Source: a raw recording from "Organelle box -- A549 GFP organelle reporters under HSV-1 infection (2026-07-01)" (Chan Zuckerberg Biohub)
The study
Live A549 human lung adenocarcinoma cells, each well carrying one GFP-tagged organelle marker, are left uninfected or given mCherry-tagged herpes simplex virus 1 (HSV-1) at MOI 3 and imaged by spinning-disk confocal.

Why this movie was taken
It is one of 16 infected fields (well B1) with the NPM1 marker; 9 uninfected fields come from well A1. The collection pairs organelle reporters with label-free phase, viral and DNA signals; this field was not chosen for any event. Top left: GFP-NPM1 (nucleolus marker), a maximum projection that may not span the full cell depth. Top right: phase reconstructed from brightfield, one plane. Bottom left: the virus's mCherry, which fills infected cells, one plane. Bottom right: Hoechst (DNA), one plane. There are only 7 frames, at 0, 3, 6, 9, 12, 15 and 18 h after virus was added; cells can move, divide or detach unseen between them. Scale 0.351 µm per pixel. Fluorescence has fixed contrast and gamma 0.7; the brightest parts can saturate. Bleaching, drift and focus are uncorrected. Fields of one well may overlap and are not independent replicates.

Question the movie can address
Do the NPM1 signal, nuclei, cell shape and viral mCherry change over 18 h after virus addition, and if so when and in which cells?

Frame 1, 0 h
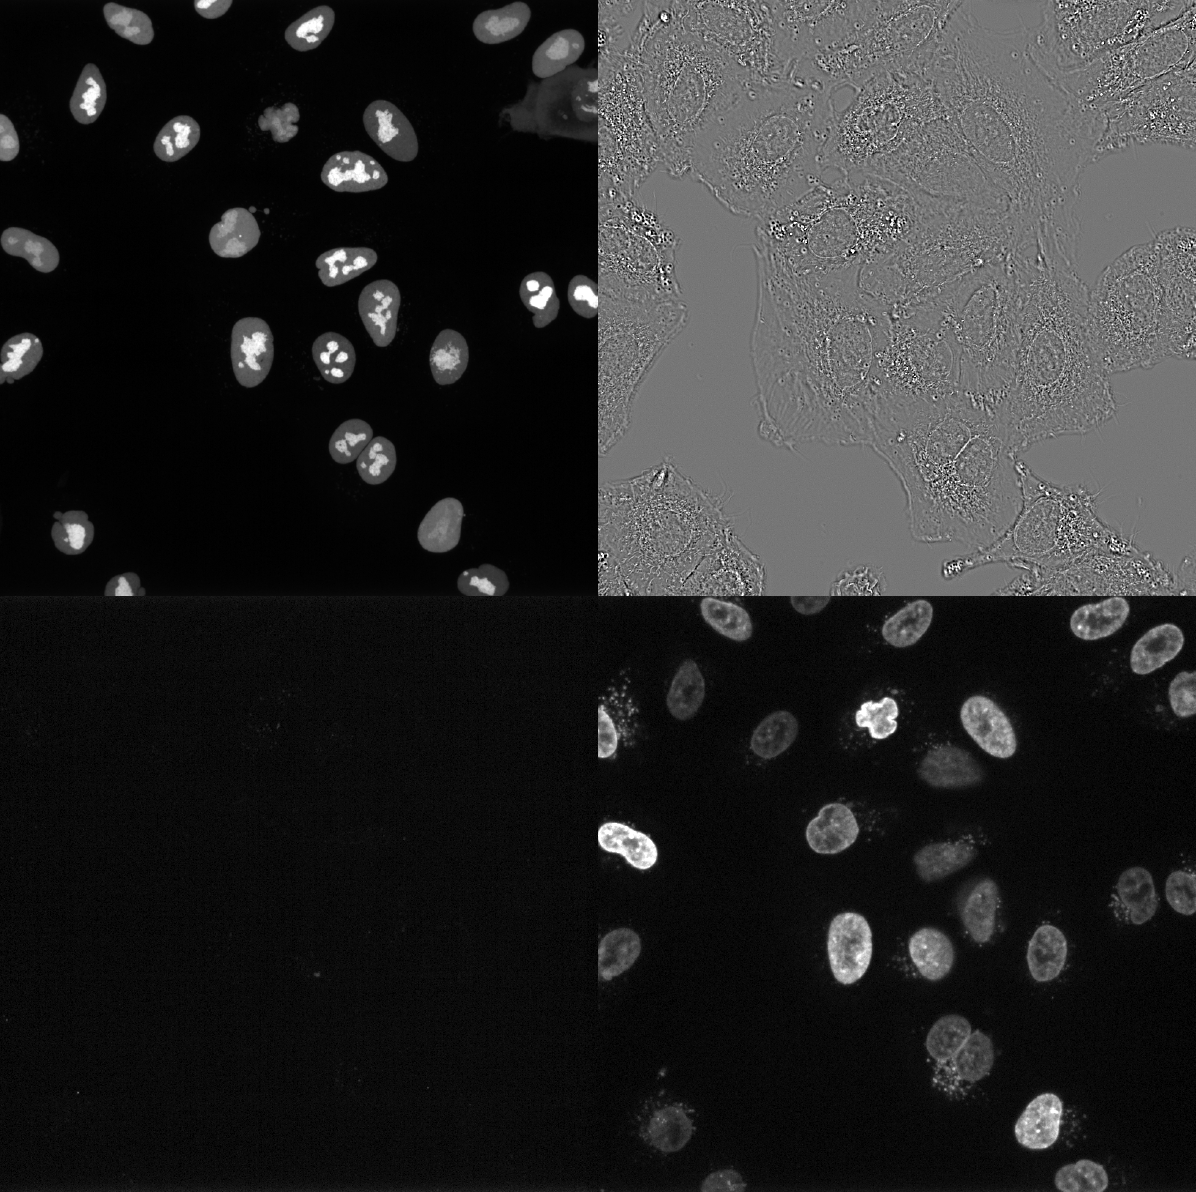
These A549 cells are still in their pre-infection state, so this frame is the baseline. They lie flat and spread in epithelial patches with open substrate between them, and phase shows granular cytoplasm around oval nuclei. NPM1 is an abundant chaperone of the nucleolus's outer granular component, where ribosomal subunits are assembled. It exchanges constantly with the nucleoplasm, so its distribution reports nucleolar organisation. Here most nuclei hold GFP-NPM1 in bright, lobed or rounded nucleoli over a dimmer nucleoplasmic pool.

The cells already differ. A few nuclei have weak nucleolar contrast, and one near the lower edge of the central patch is almost uniform. One small, lobed nucleus has intense Hoechst and dim NPM1, which suggests compacted chromatin, perhaps in a dying cell. A cell at the field's edge also carries GFP through its cytoplasm. With virus only just added, these are probably pre-existing differences. The Hoechst specks beside many nuclei may be dye held in lysosomes, or mitochondrial DNA.

HSV-1 delivers its genome through nuclear pores and replicates in the nucleus; in other studies it pushes host chromatin aside and redistributes nucleolar proteins. The virus's mCherry is essentially absent, as expected before viral genes are expressed. The experiment asks whether and when nucleoli, chromatin and cell shape change as mCherry appears.

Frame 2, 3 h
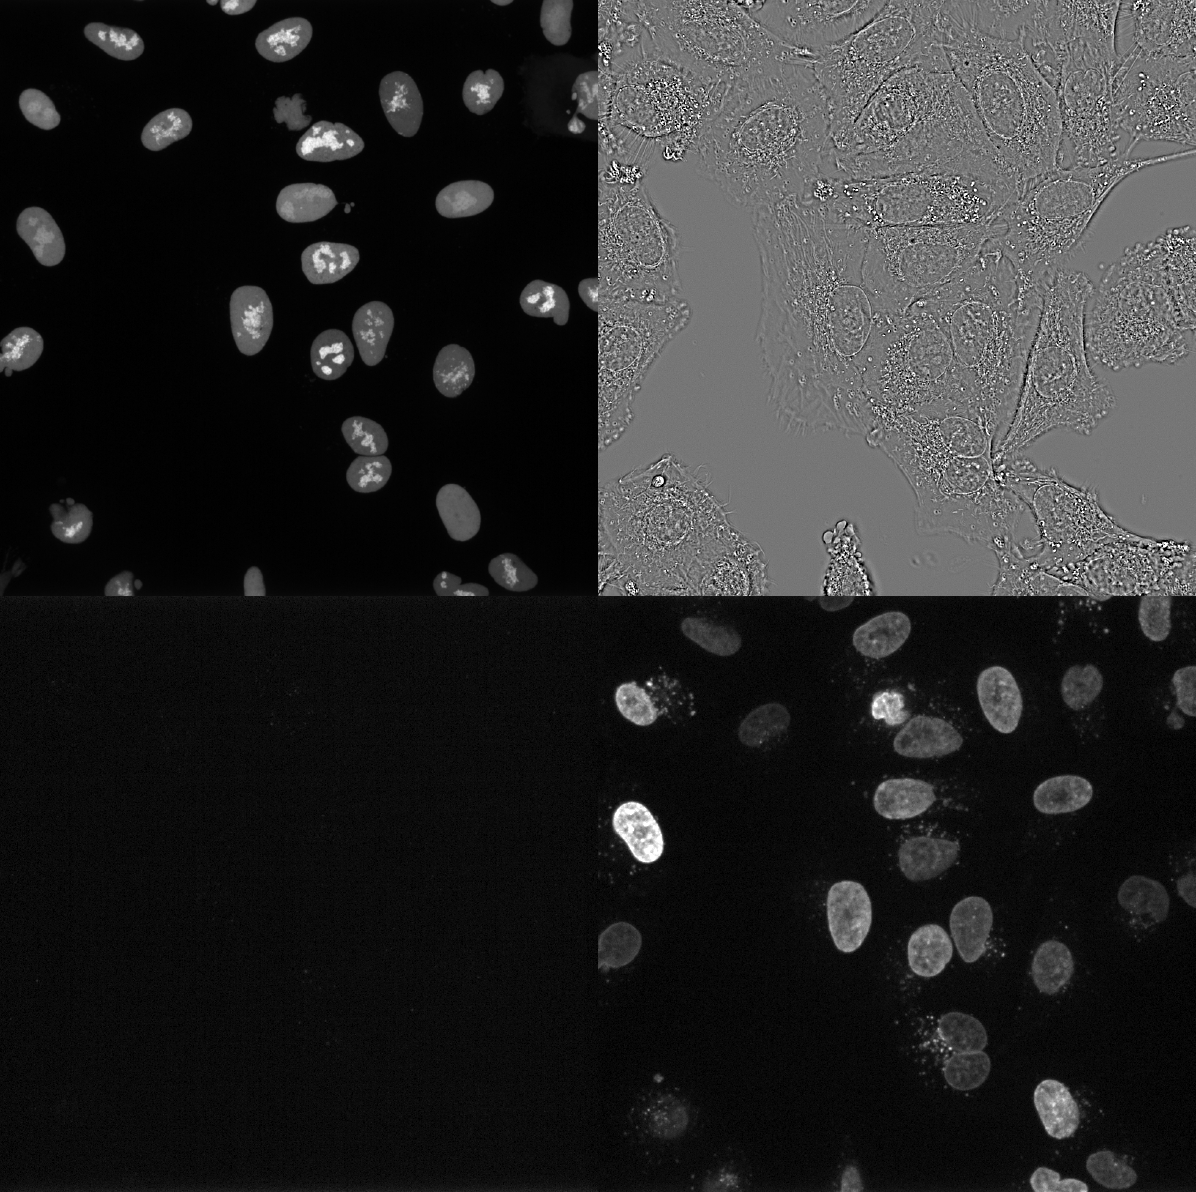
Nucleoli are loosening in many cells before any viral mCherry is detectable. In the large nucleus on the left of the central patch, the pear-shaped nucleus and the abutting pair, compact GFP-NPM1 bodies have become thinner, dimmer clusters of granules; bright nucleolar area falls from about 71 to 31 µm² in the pear-shaped nucleus and from 88 to 58 µm² in the large one. The nearly uniform nucleus at the patch's lower edge has lost its remaining nucleolar contrast. This fits NPM1 leaving the granular component, but the surrounding nucleoplasm brightens by less than a tenth, so the protein is spread thinly or partly lost.

The response is uneven: a round central nucleus keeps dense nucleoli, perhaps because cells received different viral doses or are at different cell-cycle stages. Three uninfected fields imaged the same way keep compact nucleoli at 3 h, losing at most a tenth of nucleolar brightness where this field loses about a third. Light, dye and bleaching alone are therefore poor explanations, and early infection or the inoculum itself is more likely. In other studies, HSV-1 redistributes NPM1, partly through its UL24 protein (PMC3019417); which viral step acts here is not shown.

The cells remain attached and spread while moving and changing shape, and most nuclei stay oval without obvious chromatin displacement. The condensed, lobed nucleus persists, so its fate remains unresolved.

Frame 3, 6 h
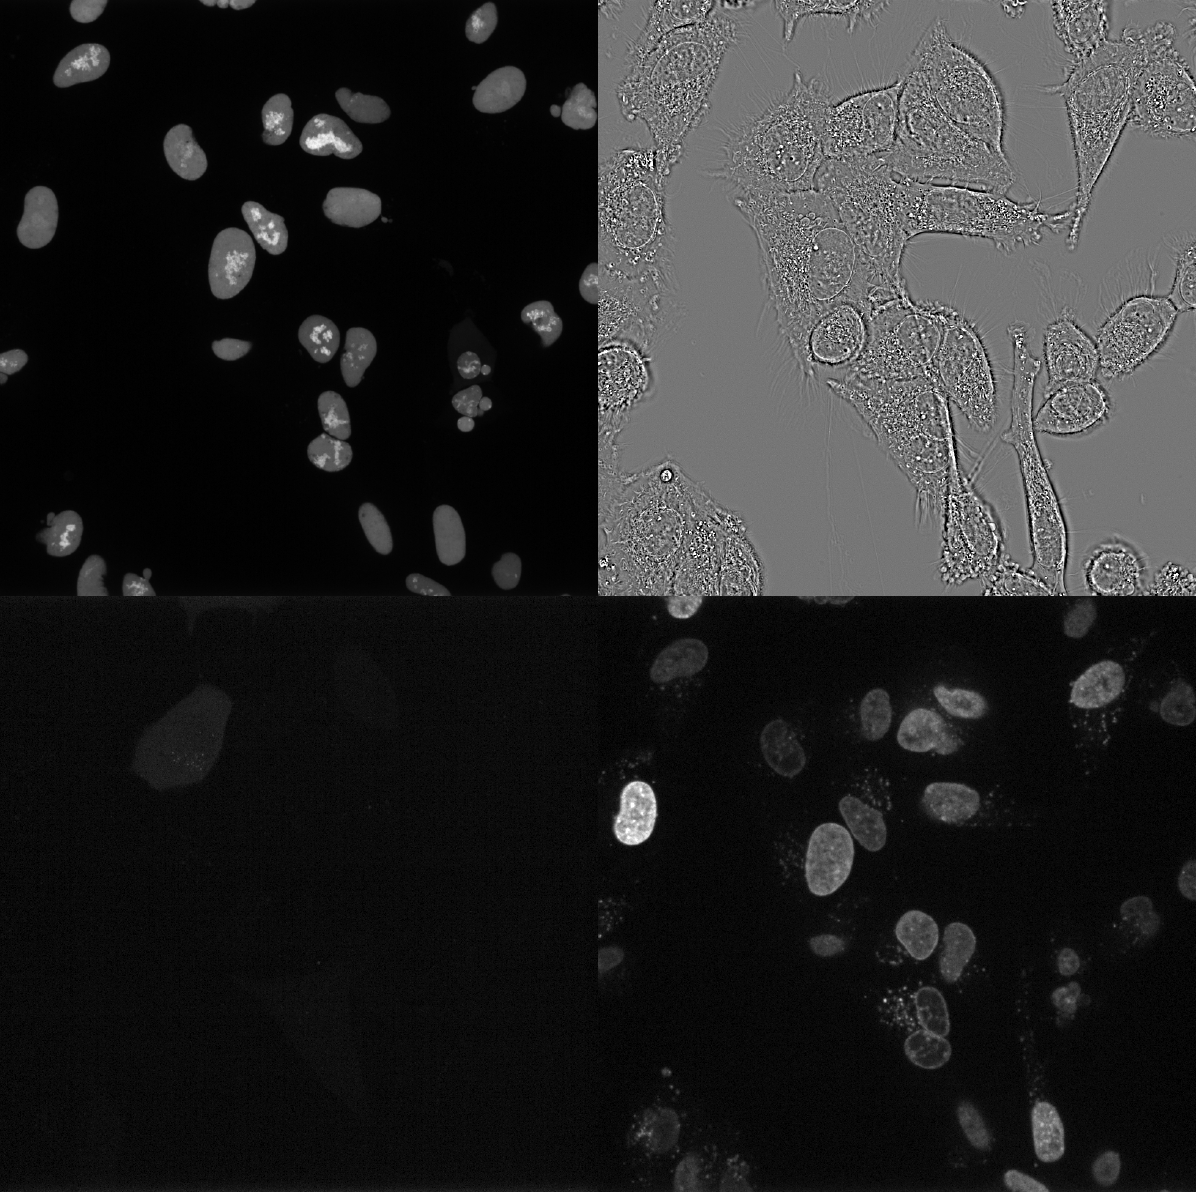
Infection has now become detectable: one cell at the upper left of the central patch shows faint mCherry throughout, so it is expressing viral genes. Its nucleus, probably one that had distinct nucleoli at 3 h, is almost uniform for NPM1. A cell at the top edge is weakly positive too, and still fainter mCherry outlines one of the two cells at the top of the patch and the cell holding the abutting nuclei. In those nuclei Hoechst is now concentrated at the rim and small voids interrupt GFP-NPM1. Growing viral replication compartments could displace both, though Hoechst samples only one plane.

Nucleolar loosening has spread: the round central nucleus's dense nucleoli are now clusters of small beads, and several other nuclei are nearly uniform without clear mCherry. One bean-shaped nucleus keeps a large, dense nucleolus. Uninfected fields show no such loosening at 6 h, so NPM1 redistribution seems to be an infection-associated change that often precedes detectable reporter.

Cells have also pulled in their margins, leaving thin retraction fibres and wider gaps; a few are rounded, consistent with weakening adhesion. Occupied area drops from about three quarters of the field to two thirds, whereas uninfected cells are closing their gaps. Two small neighbouring cells contain nuclear fragments, perhaps from faulty division, since some uninfected A549 cells are micronucleated too. The condensed, lobed nucleus can no longer be identified.

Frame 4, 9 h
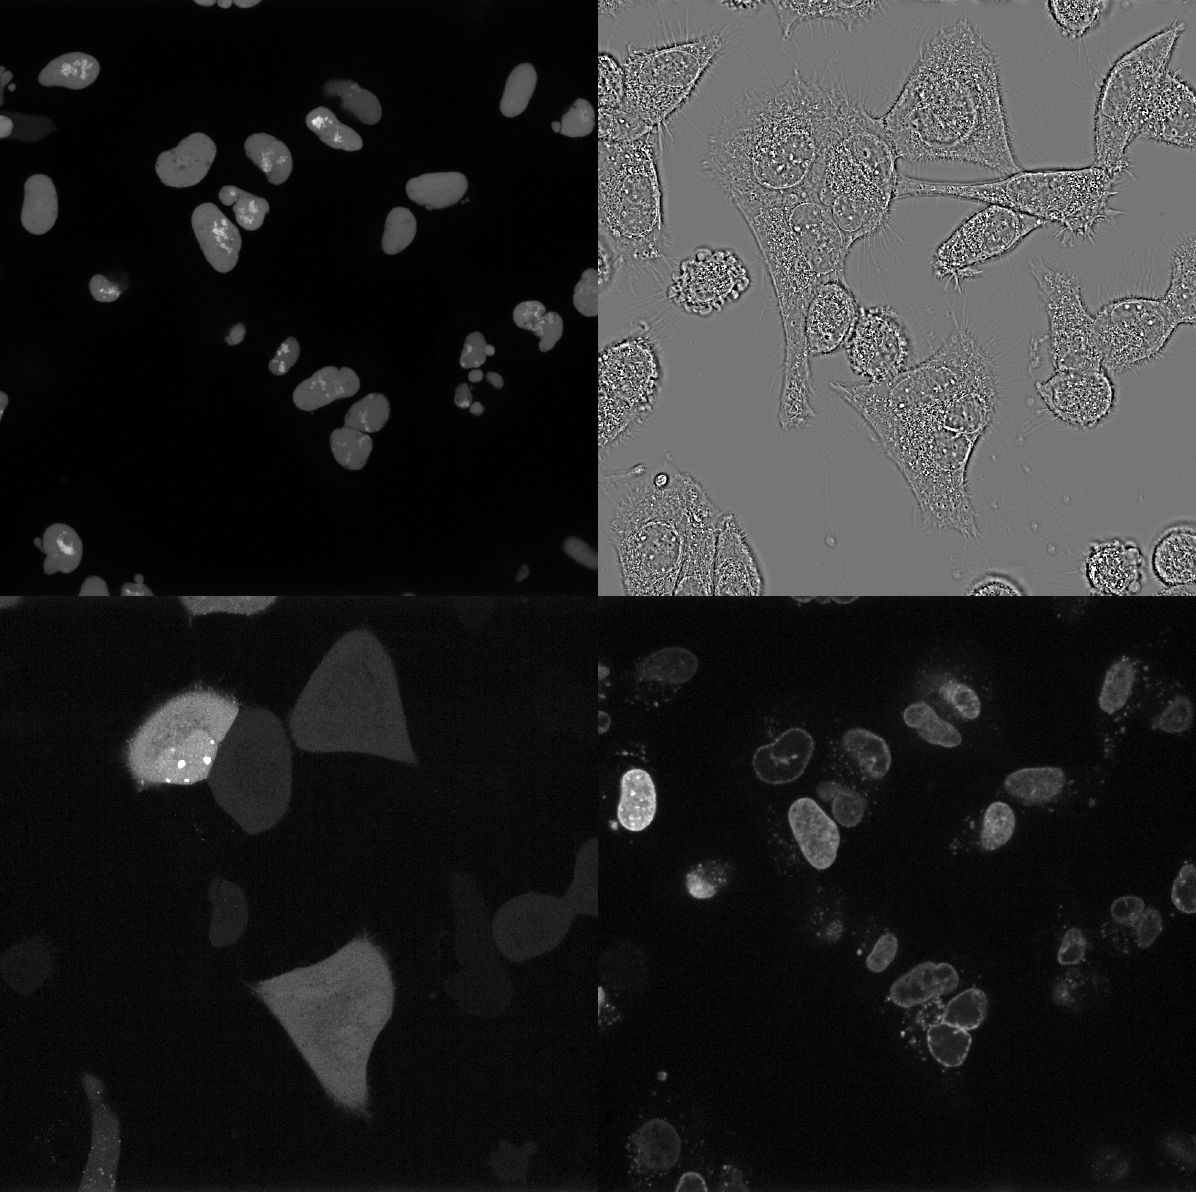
Viral gene expression accelerates sharply: the first mCherry-positive cell is now bright, with a few intense puncta inside the Hoechst outline of its nucleus, and the triangular cell follows. Several others have become faintly or moderately positive, probably because viral dose and the timing of genome delivery differed.

In the brightest cell, the nucleus has swollen by about a third in projected area since 6 h and Hoechst is confined to a thin rim and an inner strand, while NPM1 is almost uniform. Expanding replication compartments probably push host chromatin outward, as described in other HSV-1-infected cells (PMC6832731). The triangular cell's abutting nuclei also have hollow, beaded rims.

Cells may also be fusing. The pear-shaped nucleus, in a separate cell at 6 h, now lies within the triangular outline under equally bright mCherry. Two other positive outlines at the top of the patch each enclose two nuclei, including the bean-shaped one, that seemed to belong to separate cells before. Close overlap remains possible without a membrane label.

NPM1 does not simply track mCherry. The bean-shaped nucleus keeps a shrunken but bright nucleolus within a positive outline, perhaps because reporter reached it from a neighbour. Several reporter-negative cells have uniform NPM1, some of which had weak nucleolar contrast from the start.

Cells continue to retract, and several have left the lower part of the field. One rounded, blebbing cell with condensed DNA lacks clear mCherry, so death may not always follow strong viral expression.

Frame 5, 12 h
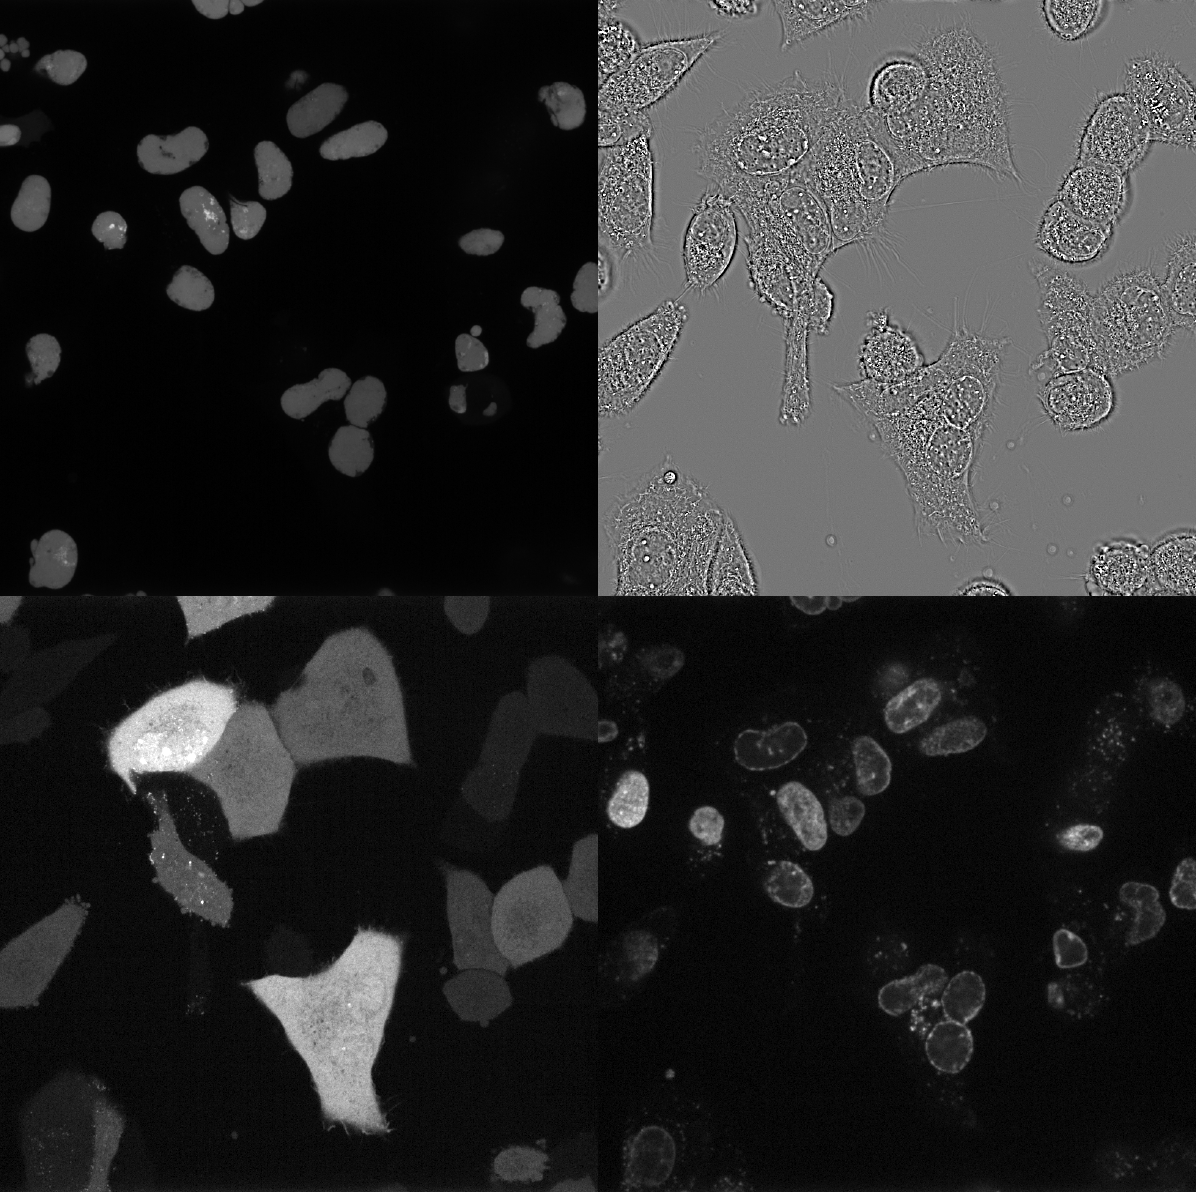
Viral gene expression is now spreading through most of the field. The first positive cell and the triangular cell are far brighter, their positive neighbours have risen too, and cells at the left and right margins have joined them. This probably reflects staggered primary infections, though spread between cells is possible. In the first cell, the mCherry puncta have multiplied into a cluster over the nucleus's chromatin-poor interior, perhaps in viral replication or assembly domains.

NPM1 dispersal now tracks the reporter better: about three quarters of nuclei are nearly uniform, up from two fifths at 9 h, while uninfected fields stay below a tenth. Nuclei in the two neighbouring positive cells have lost their distinct nucleoli, and more positive cells show rim-weighted Hoechst. Conversely, a cell wedged beneath them, with mCherry barely above background, keeps nucleolar NPM1 and chromatin-filled Hoechst.

Both of those neighbours still hold two nuclei and the triangular cell three, each under one continuous mCherry field, whereas other touching cells meet at sharp reporter steps. That favours fusion over chance overlap.

Positive cells can stay spread, while the elongated, weakly positive cells at the right have shortened and rounded up. The blebbing cell called possibly dying at 9 h has probably re-spread nearby, still reporter-negative with a compact nucleus, so that blebbing need not have meant death.

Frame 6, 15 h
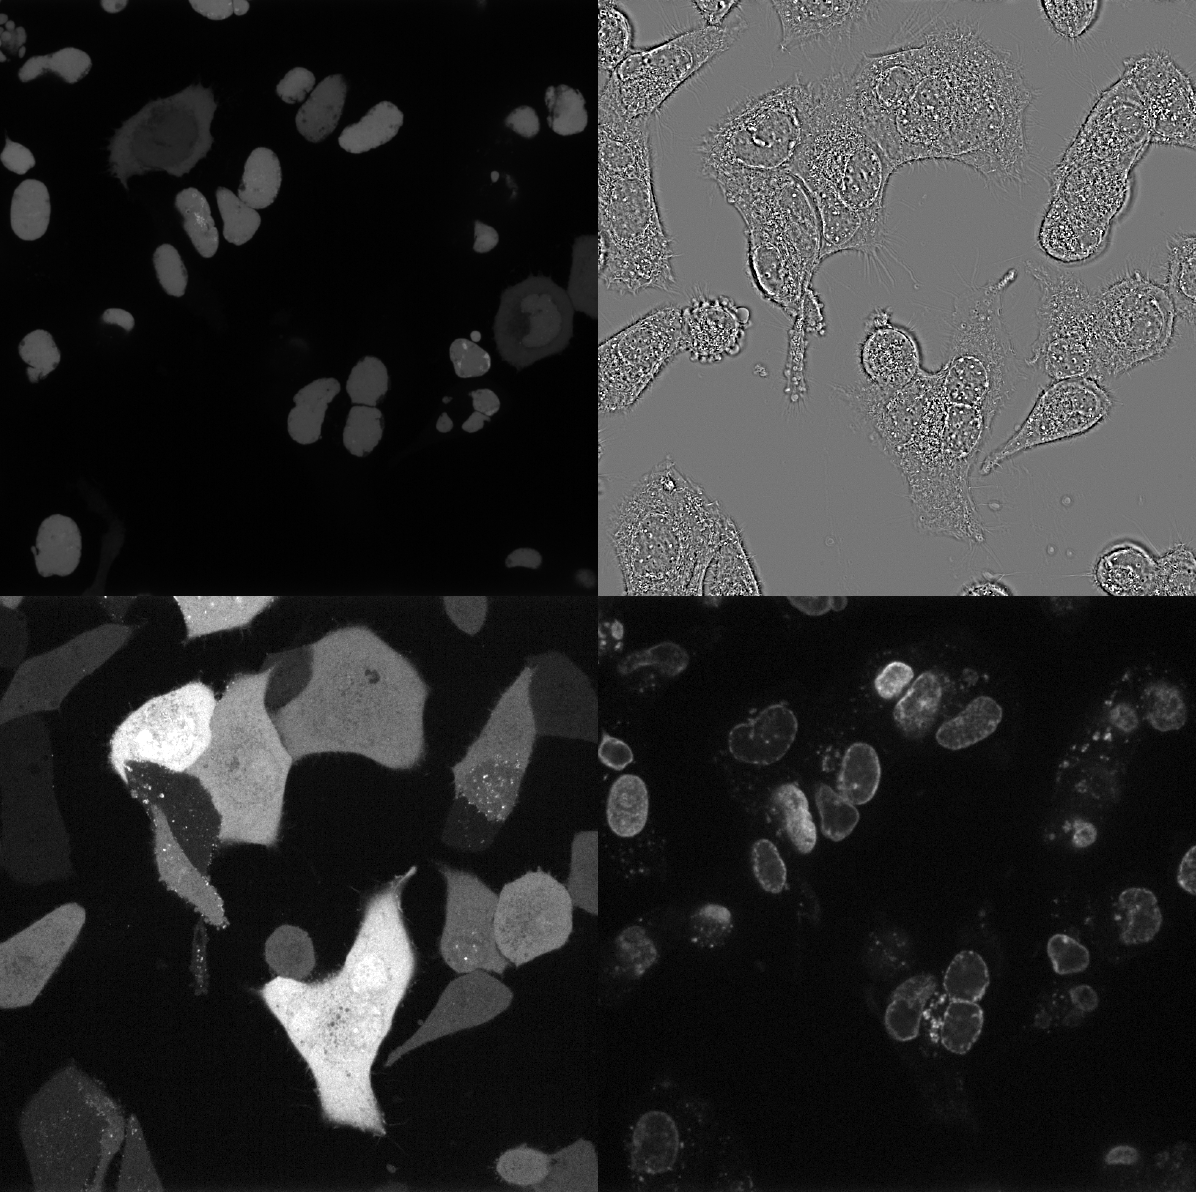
Nuclear containment is failing in at least three infected cells. GFP-NPM1 now fills the cytoplasm of the first positive cell, of the rounded cell at the right and of its neighbour at the field's edge, and the first cell's nucleus has become darker than its cytoplasm. At 12 h all three kept NPM1 inside the nucleus. Uninfected cells also release NPM1 around division, but here Hoechst still outlines the nuclei and no mitotic chromosomes are visible, so this is probably leakage through a damaged envelope or altered transport. The leaking cells retain mCherry, so gross plasma-membrane rupture is unlikely. In other studies, HSV-1's US3 kinase phosphorylates lamin A/C and helps capsids leave the nucleus (PMC13228041). High reporter alone doesn't predict this: the triangular cell is brighter than the rounded one, yet keeps NPM1 nuclear, and the edge cell is only moderately bright.

Viral expression keeps spreading. The wedged cell is now weakly positive, with only remnants of nucleolar NPM1, and the round cell beside the triangular one and the elongated pair at the right have brightened.

The 12 h re-spreading looks temporary: probably the same reporter-negative cell is blebbing again, with crescent-shaped chromatin and NPM1, making apoptosis more likely.

